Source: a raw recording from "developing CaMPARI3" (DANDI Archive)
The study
CaMPARI is a fluorescent calcium sensor that violet light converts permanently from green to red while calcium is high. It also dims reversibly when it binds calcium. To develop CaMPARI3, the authors expressed CaMPARI1 and candidate variants in mice with viral vectors and compared them by two-photon imaging of living visual cortex.

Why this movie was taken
It is one test of CaMPARI1 variant 12, delivered by retro-orbital injection of a PHP.N-capsid virus, in living mouse phpV12-2 (P60), about 115 µm deep, imaged at 950 nm during visual stimulation (type and timing not stored). The metadata mention photoconversion, but no violet-light times are given. Left: fluorescence, darker when calcium rises. Right: same area, dimming below each pixel's 85th percentile in this clip, in noise units, shown white; flickering mottle is noise. Each of 150 frames averages 12 raw frames (0.4 s apart; 0–59.6 s), smoothed in time and space. The view is a 172×172 px crop of a 512×512 field, enlarged 2-fold; scale unknown. Crop and excerpt were placed using local dips in the authors' traces, so this is not a random sample. Motion and bleaching are uncorrected; tissue movement, stray light or vessel shadows can also show.

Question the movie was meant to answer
Does this variant's fluorescence change during the recording, and if so where, when and for how long?

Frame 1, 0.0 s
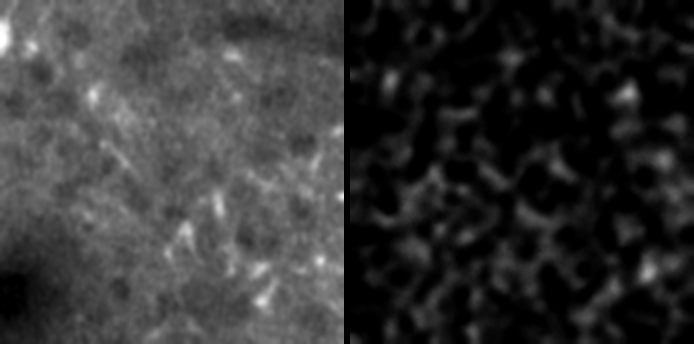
This is the superficial cortex of a living mouse, about 115 µm down, probably layer 1 or upper layer 2. Here, dendrites and axons weave a dense neuropil around scattered cell bodies. When visual input drives these neurons, voltage-gated channels and NMDA receptors are known to admit calcium, which pumps and buffers then clear. In CaMPARI, calcium-loaded calmodulin grips its partner peptide and shifts the chromophore toward a dimmer state, reversibly. Active cells or processes should therefore darken, then recover as calcium falls. Permanent photoconversion also needs violet light, and none is documented here. The test is whether variant 12 reports such activity, and whether it does so in single cells or across the shared neuropil.

The virus has delivered sensor widely: the neuropil glows almost continuously, with brighter short segments that are probably dendrites or other processes cut by the focal plane. Small round dark spots are probably somata or nuclei holding little sensor, and the large shadow at one edge is probably a blood vessel. The dimming map shows only scattered weak patches, none clearly outlining a cell, so there is no convincing calcium event yet. One frame cannot separate low activity from noise, so this serves as the starting state.

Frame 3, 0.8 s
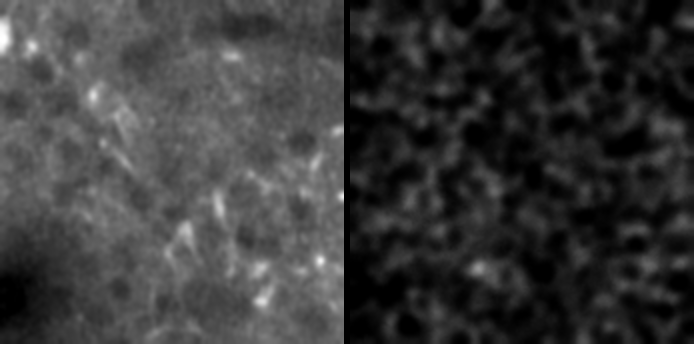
The neuropil dims slightly but broadly, while no single cell gives a convincing calcium event. Mean fluorescence falls by about 1% from the start to 0.8 s, and weak dimming spreads over nearly the whole field as the isolated patches of the first frame blend into it. One brighter spot appears in the neuropil near the centre of the lower half, but it fills no soma and follows no bright process.

Many axons and dendrites admitting calcium together could lower fluorescence this way. So could anything that removes light from the whole field, such as more blood in vessels above the plane: in mice expressing calcium-insensitive GFP, two-photon signals in visual cortex also change by around a percent, apparently through blood absorption (PMC12119086). The bright processes and soma-like spots keep their places, so a sideways shift of the tissue is not the cause. A real local event will need to stand out from this shared change and keep the shape of a cell or process.

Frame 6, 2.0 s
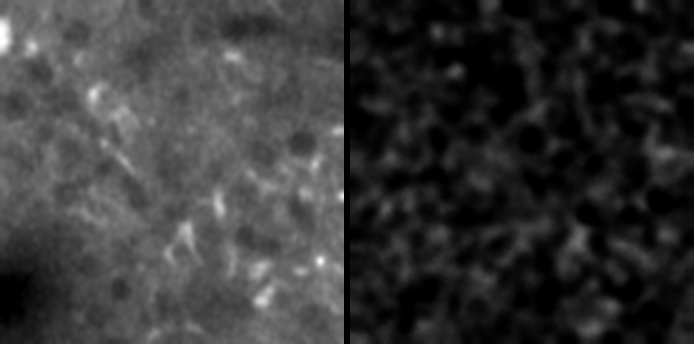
The neuropil's shared dimming reaches its deepest point near 1.2 s, about 1% below the start, and begins to recover by 2.0 s, still without a clear calcium event in any cell. Weak dimming covers most of the map at 1.2 and 1.6 s and thins by 2.0 s. Such a rapid, shared change could be calcium rising and falling in many fine processes, or a brief loss of light across the field.

One candidate stands a little above it: a small patch that strengthens from 1.2 to 1.6 s and persists at 2.0 s, in neuropil between a short bright process and a fainter one below it, beside a dark soma-like spot. Calcium entering a dendrite or a cluster of synapses could produce it. However, it is weak, follows no process, and owes part of its persistence to smoothing in time. The earlier spot near the centre of the lower half has largely faded, fitting noise or a brief change. The outlines of soma-like spots vary only as much as noise would make them.

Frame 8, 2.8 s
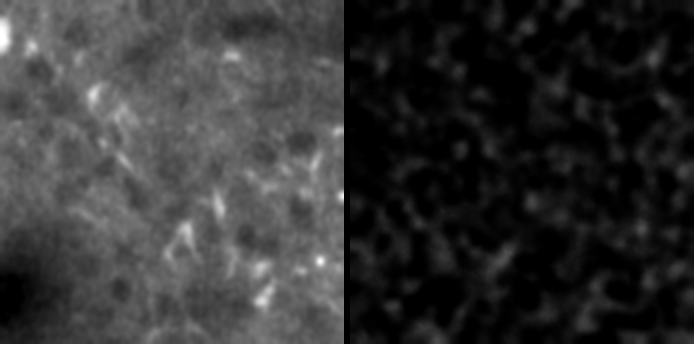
The neuropil continues to recover from its shared dimming, gaining about 0.6% in mean fluorescence between 2.0 and 2.8 s, and no cell shows a convincing calcium event. The patch between the two bright processes fades at 2.4 s and has nearly gone by 2.8 s along with most others, so it probably belonged to the shared change or to noise. A fade within a second is also quick for this sensor family: purified CaMPARI1 releases calcium at 0.29 per second, a half-time near 2.4 s (PMC6202339), although variant 12 may be faster.

A new candidate is a short oblique streak just outside one limb of the forked bright process. Faint at 2.0 s, it becomes more distinct by 2.8 s while most of the map grows quieter. Calcium entering a thin neighbouring dendrite or axon could produce it, but it runs beside the limb rather than over it and is no stronger than the noise patches around it.

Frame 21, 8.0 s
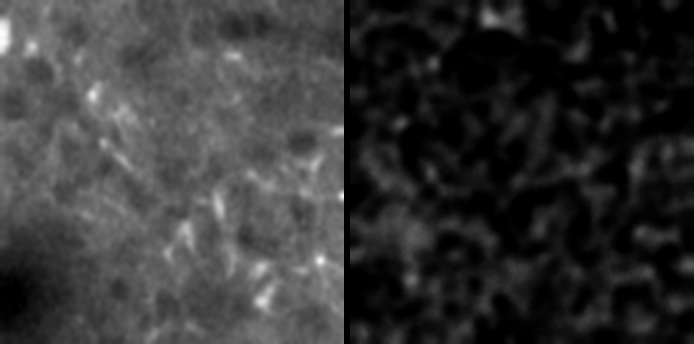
The neuropil first brightens and then dims again, without a clear cell-shaped calcium event. Mean fluorescence peaks at 4.8 s, when the map is nearly quiet, and falls by about 1% by 8.0 s, most strongly in the neuropil beside the large, probably vascular, shadow. Many synapses and fine processes admitting calcium together could dim neuropil this way. A vessel that fills with blood would also darken the tissue, most of all at its border, and here the shadow's border does dim most.

The streak beside the forked process became a faint hook by 3.6 s and was largely gone by 4.4 s, so it does not support activity in a neighbouring neurite. A compact patch in the neuropil at the upper edge, clear at 7.2 and 8.0 s, is the best local candidate, though it outlines no cell or process. The processes and soma-like spots hold their positions, so these changes are not simple sideways movement. Whether either patch persists will matter.

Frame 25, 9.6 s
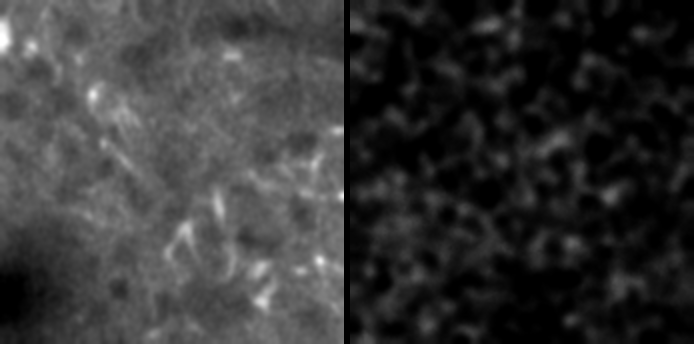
The neuropil reaches the bottom of a shared dimming at 8.8 to 9.2 s and has just begun to recover by 9.6 s, again with no clear calcium event in a cell. Weak dimming covers the whole field but is strongest beside the large shadow, where fluorescence falls roughly twice as far as in distant neuropil. Shared synaptic calcium could do this; greater absorption by blood in and above a vessel would add exactly this bias toward its border.

The most consistent local change is a compact spot on the shadow's flank, which dims by up to about 8% at 8.8 s and largely fades from the map by 9.6 s. A small group of synapses or a dendrite is possible, but the site is dim and poor in signal. The upper-edge patch fades over the first second, leaving only a weak remnant. A short oblique patch also appears in the central neuropil at 9.2 s and remains at 9.6 s, without following a visible process. None of these takes on a neuronal shape.

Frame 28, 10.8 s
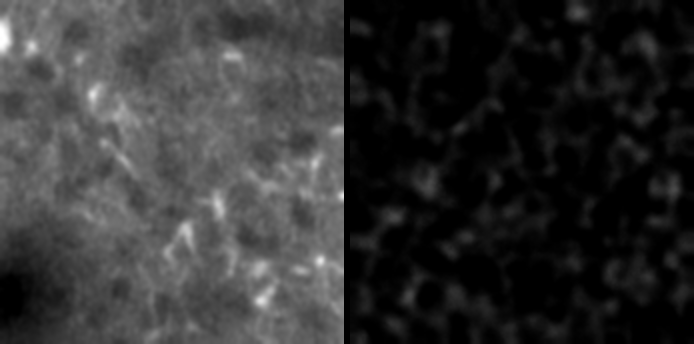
The neuropil moves closer to its bright, low-calcium level, and the neurons again show no clear calcium event. Mean fluorescence rises by about 0.8% from 9.6 to 10.8 s, and weak dimming thins across most of the map, including beside the large shadow. Calcium falling together in many fine processes could brighten neuropil this way, and so could blood leaving vessels that had been absorbing light.

The central oblique patch weakens steadily and is essentially gone by 10.8 s. That lifetime would suit a small dendritic or synaptic signal, yet it never joined a visible process and it faded together with its surroundings. A compact patch instead gathers in neuropil between the long oblique process and the shadow at 10.4 and 10.8 s; it is weak and traces no cell. Fine side branches and soma-like spots look clearer in some frames than others, but the tissue's pattern as a whole does not change, so these are probably noise rather than structures entering the plane.

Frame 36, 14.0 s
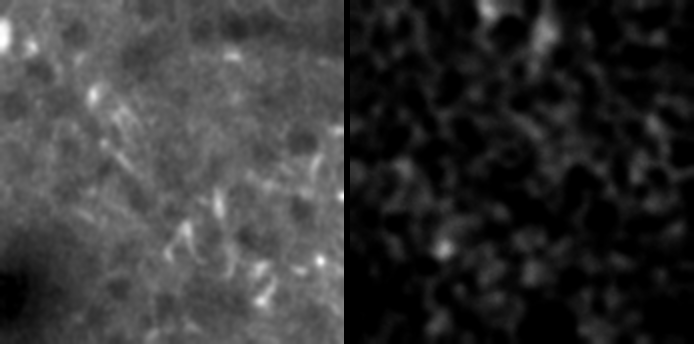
The neuropil first continues toward its bright, low-calcium level, then dims broadly. Mean fluorescence peaks at 12.4 s, when the map is nearly empty and the patch between the long oblique process and the large shadow is lost. It then falls by about 1.7% within 1.6 s, so that weak dimming covers most of the map at 13.6 s and more at 14.0 s. Many axons and dendrites admitting calcium together, perhaps during visual input, could cause so rapid and shared a change, but so could absorption by blood or another loss of collected light.

Three foci stand out at 13.6 and 14.0 s: a compact spot outside the shadow, and two patches at the upper edge, one beside a sensor-poor spot. The upper-edge patch nearer the middle has dimmed by about 9%, several times more than the field, and is deeper than other stretches of that edge. They are the strongest local candidates so far, though none fills a soma or follows a neurite. Recovery in place would favour calcium, without proving it.

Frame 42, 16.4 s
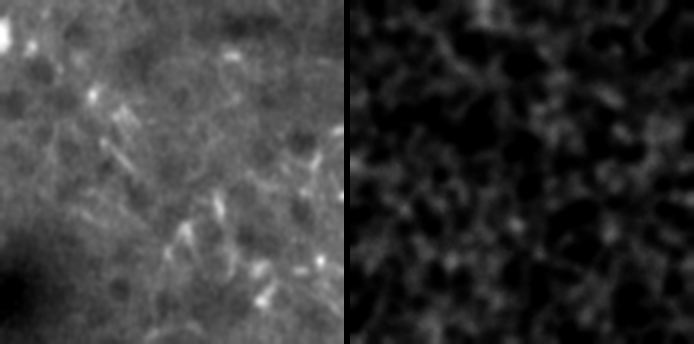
The neuropil recovers part-way from its broad dimming and then dims again, still without a clear calcium event in any cell. The three foci fade in place: the spot outside the large shadow loses its compact shape by 14.8 s, and the upper-edge pair is nearly gone by 15.2 to 15.6 s. Calcium leaving a few fine processes could do this, though purified CaMPARI1 lets go of calcium with a half-time near 2.4 s (PMC6202339), so a signal gone within a second would need a faster variant or a non-calcium cause.

Weak dimming returns across most of the map at 16.0 s and strengthens at 16.4 s, a fall of about 1% from 15.6 s, with one upper-edge focus reappearing near its earlier site, already about 7% below its bright level. Repeated visual input to many axons and dendrites could produce such shared episodes, but without stimulus times this cannot be tested. The bright processes and soma-like spots keep the same pattern through both episodes, so tissue movement is a poor explanation for them.

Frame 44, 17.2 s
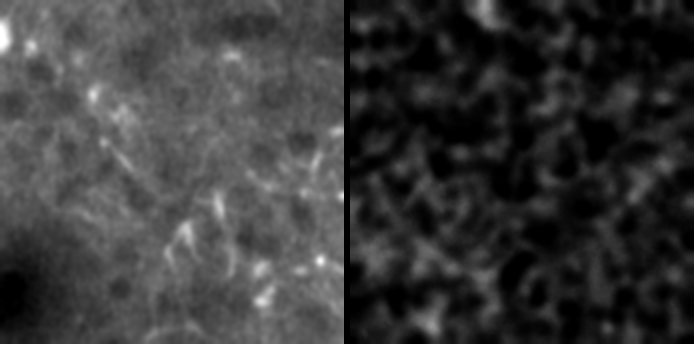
The neuropil's second dimming within a few seconds deepens and becomes patchier, strongest along the border of the large shadow and at the upper edge, but no soma dims as a unit. Beside the shadow, weak patches at 16.8 s spread and partly join by 17.2 s, while a compact spot farther along its flank strengthens. Calcium entering many synapses and fine processes together could do this. The probable vessel is a strong rival, because the shadow also looks slightly broader as the field darkens, as it would if the vessel swelled and absorbed more light; in mouse visual cortex, vessels that widen lower the fluorescence of nearby calcium-insensitive GFP (PMC12119086).

The upper-edge focus, already present at 16.4 s, deepens to about 9% below its bright level. Its return near the site that dimmed at about 14 s makes it the best candidate for repeated local activity, although it still traces no neurite. The labelled processes hold their pattern, so movement is not needed to explain either change.

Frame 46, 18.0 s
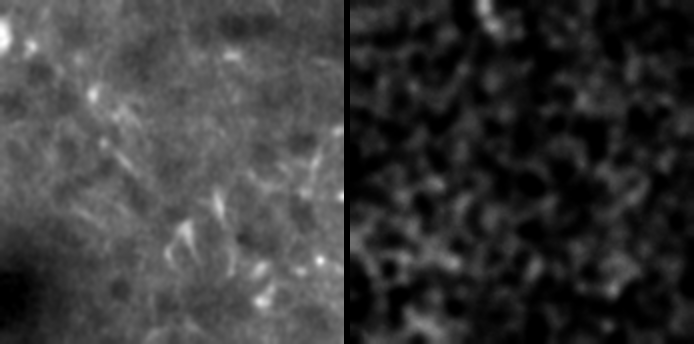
The upper-edge neuropil keeps its focal dimming while the wider episode passes its lowest point, at about 17.6 s, still with no soma responding as a unit. At 18.0 s mean fluorescence has barely begun to rise. The focus has now lasted about 1.6 s, stays about 9% below its bright level, and lengthens into a short oblique streak. Calcium spreading along a short piece of dendrite or axon could do this, and its depth, several times that of the field, makes it less likely to be only shared brightness loss. However, no labelled process is visible there.

Beside the large shadow, dimming breaks into smaller patches, although tissue there is still the darkest relative to its bright level, as swelling of a probable vessel or stronger synaptic input would predict. A weak patch gathers around the two bright clumps far from the shadow, but the clumps fade no more than the field does, so there is no sign of separate calcium entry in them.

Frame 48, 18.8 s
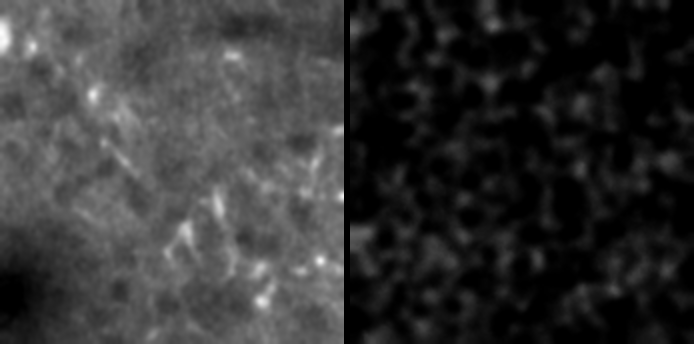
The neuropil recovers from its broad dimming, returning most of the tissue toward its bright, low-calcium level about 3 s after onset, with no soma having responded as a unit. Dimming weakens almost everywhere at once by 18.4 s and is sparse, though not gone, by 18.8 s. Calcium leaving many fine processes after shared input could do this, but so could blood draining from vessels that had been absorbing light; bright processes, neuropil and most soma-like spots dim and recover by similar fractions, which a shared loss of light would predict.

The upper-edge streak shrinks in place at 18.4 s and leaves only a weak dot at 18.8 s. Appearing and recovering near the same site twice keeps it the best candidate for local synaptic or dendritic activity, though its fading along with its surroundings weakens the case for an independent signal. The patch around the two bright clumps also breaks up, so activity there gains little support.

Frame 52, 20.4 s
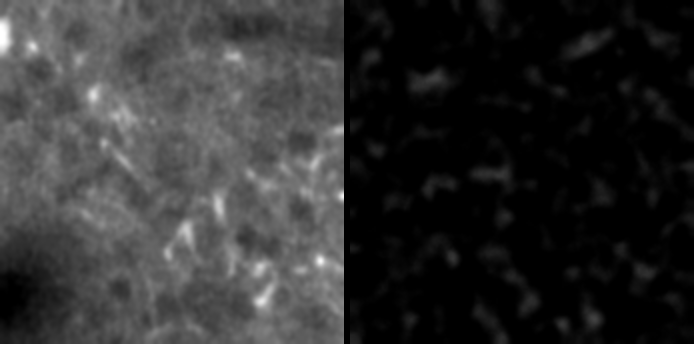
The neuropil settles further toward its bright, low-calcium level. Mean fluorescence gains another 1% and shared dimming thins steadily until only isolated patches remain by 20.4 s, as expected if calcium finishes leaving the sensor, or if light lost to a shared cause such as blood absorption returns.

A faint ring in neuropil outside the large shadow at 19.6 s is the nearest thing yet to a soma outline. Calcium in cytoplasm around a nucleus could look like this, but the ring matches no visible cell and shrinks to a dot within a second, so noise is likelier. Two patches last about a second, one beside a bright clump above the long oblique process and one near that process's lower end. Local dendritic calcium is possible, but neither follows a neurite. The earlier upper-edge focus does not clearly return.

The labelled processes and soma-like spots keep the pattern they had during the dimming, so the tissue did not have to move for the neuropil to darken and recover.

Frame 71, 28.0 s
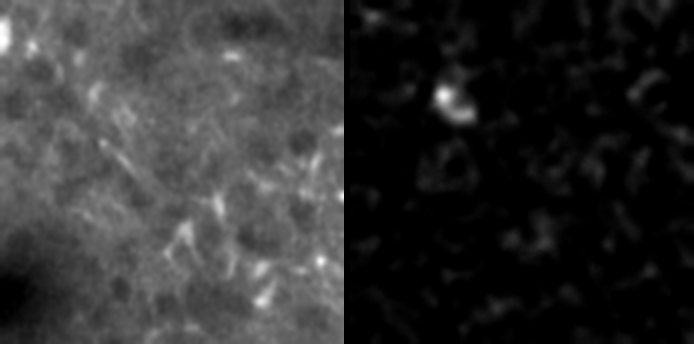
A labelled structure above the long oblique process now gives the strongest candidate calcium event so far. It begins to dim after 26.4 s and is deepest at 27.6 to 28.0 s, when fluorescence over a crescent is about 10% below its bright level. The drop is largest in the bright upper clump, at about 11%, and smaller along a curved rim toward the neighbouring clump. Calcium entering there through voltage-gated channels or receptors would dim the sensor this way. The curve could be part of the cytoplasm around a nucleus, seen where the plane grazes a cell body, though a bent dendrite is equally possible.

The surrounding neuropil stays near its bright level: weak mottle at 21.6 to 22.8 s thins by 24.0 s, and the field changes by well under 1% while the crescent forms. That argues against a change in collected light. The clump looks more hook-like at 28.0 s because one side of it dims more; neither it nor nearby processes shift appreciably, and other bright structures barely change, so movement is unlikely. Recovery in place would strengthen calcium.

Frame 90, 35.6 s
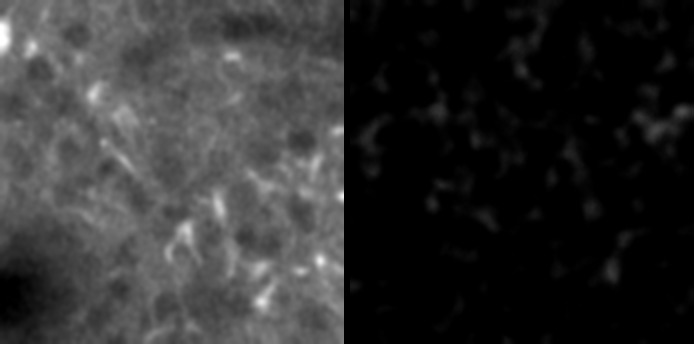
The labelled structure above the long oblique process recovers in place, making this the best-supported calcium candidate so far. Its crescent loses most of its contrast on the dimming map between 28.0 and 29.2 s, but the fluorescence itself returns more slowly: half-way by about 30.6 s, still about 4% low at 32.0 s, and back near its bright level only by about 34 s. This slow return fits a calcium sensor. Purified CaMPARI1 releases calcium with a half-time near 2.4 s (PMC6202339), so the time course probably combines pumping and buffering of calcium with slow release from variant 12, and it cannot show how quickly calcium itself cleared. The clump regains its fuller shape as its dimmed side brightens.

Weak neuropil mottle at 30.4 s is shared by much of the field, and by 34.4 s nearly all the tissue is close to its bright, low-calcium level, so the event stayed local. By 35.6 s the clump has begun to darken slightly again. With no stimulus times, a visual response cannot be claimed.

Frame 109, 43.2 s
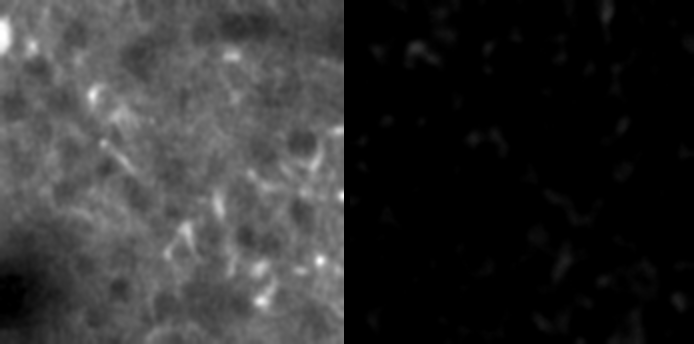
The labelled structure above the long oblique process dims again, about 8 s after its crescent. Its fluorescence falls by about 6%, centred on the same upper clump, is lowest at 36.4 s, and climbs back over roughly 4 s, while the field as a whole drops by less than 1%. No comparable patch elsewhere was as deep at that moment. A smaller calcium rise in the same cell or dendrite is the most likely cause, although random dips of this size do occur occasionally in the neuropil, so this second event is less certain than the first. On the dimming map it passes from a compact patch to an oblique streak and is gone by 39.2 s.

Weak mottle is spread through the field until 39.2 s, with a brief return of the upper-edge focus near 40 s, then gathers beside the large shadow at 40.8 s. It shrinks to patches on the shadow's flank at 42.0 s and vanishes by 43.2 s. Shared synaptic calcium or a changing vessel could contribute, though signal is poor there. By 43.2 s the neuropil and the clump are both at their bright, low-calcium level.

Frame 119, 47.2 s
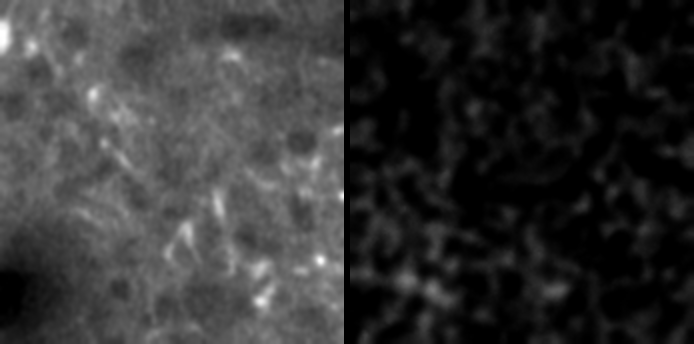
The neuropil enters another broad dimming episode, with no soma responding as a unit. It stays close to its bright, low-calcium level through 45.2 s, then weak dimming appears across the field by 46.0 s, strengthens at 46.4 s and gathers beside the large shadow by 47.2 s. Mean fluorescence falls by about 2.2%, but by nearly 4% at the shadow's border against less than 2% far from it, and the shadow itself broadens slightly. Calcium entering many axons and dendrites together, perhaps from visual input, could produce so abrupt and shared an onset. The bias toward the probable vessel, however, fits added absorption by blood, which in mouse visual cortex dims even calcium-insensitive GFP (PMC12119086). The strongest patches, a pair on the shadow's outer flank, are in signal-poor tissue.

The labelled structure above the long oblique process also dims, by about 5% at 46.4 s, and is already recovering at 47.2 s while the field reaches its lowest point. That timing hints at a separate small event, but dips this deep are common in the surrounding tissue, so it is no clear repeat of the crescent.

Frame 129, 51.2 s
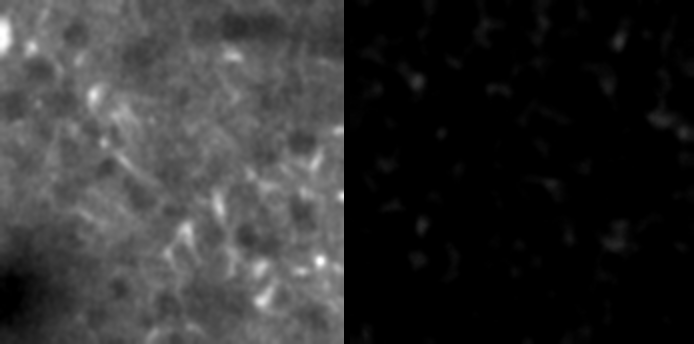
The neuropil's broad dimming ends, returning most tissue to its bright, low-calcium level about 4 s after onset, again with no soma responding as a unit. Recovery is uneven: dimming thins over most of the field by 48.4 s but lingers beside the large shadow, where small patches persist to 50.0 s. Calcium leaving the sensor more slowly in fine processes there could explain the lag. The probable vessel explains it more simply: vessels in mouse cortex dilate and relax over seconds, and the blood in them absorbs light (PMC12119086). The shadow narrows again gradually as brightness returns, though the change is only a few percent of its width and signal there is poor.

Loops of dimming near the shadow at 48.4 s resemble cell outlines, but match no clear soma and break up by 49.2 s, so they are probably mottle. Bright processes and soma-like spots keep their pattern throughout, so a depth shift is not needed to explain the recovery.

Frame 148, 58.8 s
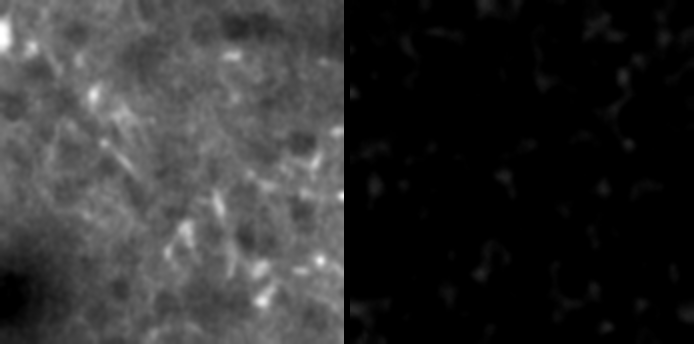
The labelled structure above the long oblique process gives a strong repeat, its deepest point about 27 s after that of its crescent. Its dimming begins together with a broad neuropil dimming near 52 s, when its upper clump has fallen by about 5%, partly recovers at 53.2 s, and then deepens to about 7% at 55.2 s as a rounded area reaching toward the neighbouring clump. Fluorescence is half-way back within about a second and near its bright level by 58 s, helped by the recovery of the whole field. Two successive calcium rises in one cell or dendrite fit this best, with the second larger; the active area is smaller than a whole soma, and none is resolved.

The shared dimming, about 1%, has not yet lifted when the site is deepest and clears between 55.2 and 56.8 s. Shared loss of light is therefore part of the signal but far too small to be all of it, and the site's surroundings fall much less. Nearby processes do not shift. By 58.8 s only weak mottle remains. Variant 12 thus probably reports recurrent local activity at this site; neuropil-wide signals and any visual response remain unproven.

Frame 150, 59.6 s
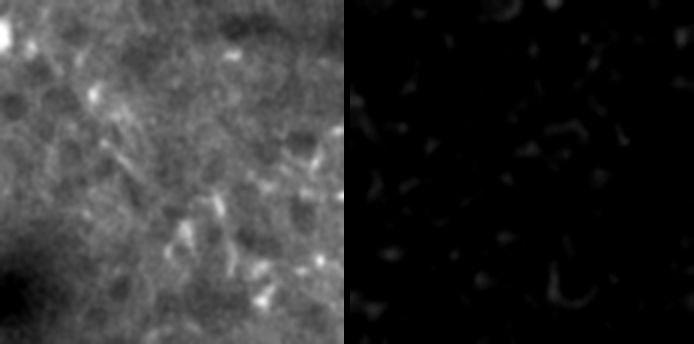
The neurons end the clip close to their bright, low-calcium level, with no new event as strong as those at the labelled structure above the long oblique process, whose clumps remain bright without clear dimming over them. The one patch that builds steadily is a hook near the lower edge, beside the paired bright clumps: faint at 58.8 s, it is clearer by 59.6 s. Calcium rising in cytoplasm around part of a nucleus, or in a bent neurite, could make this curve, but it is weak, about 1%, matches no visible cell outline, and its recovery lies beyond the clip. Other mottle rearranges, as noise would.

Overall, variant 12 probably reports recurrent local activity at one labelled site: strong dimming near 28 and 55 s and a weaker one near 36 s, each taking a few seconds to recover. The tissue kept the same pattern from start to end, so movement explains little of this. The shared neuropil dimmings remain ambiguous between calcium and absorption by blood, and nothing here shows permanent photoconversion or a visual response.

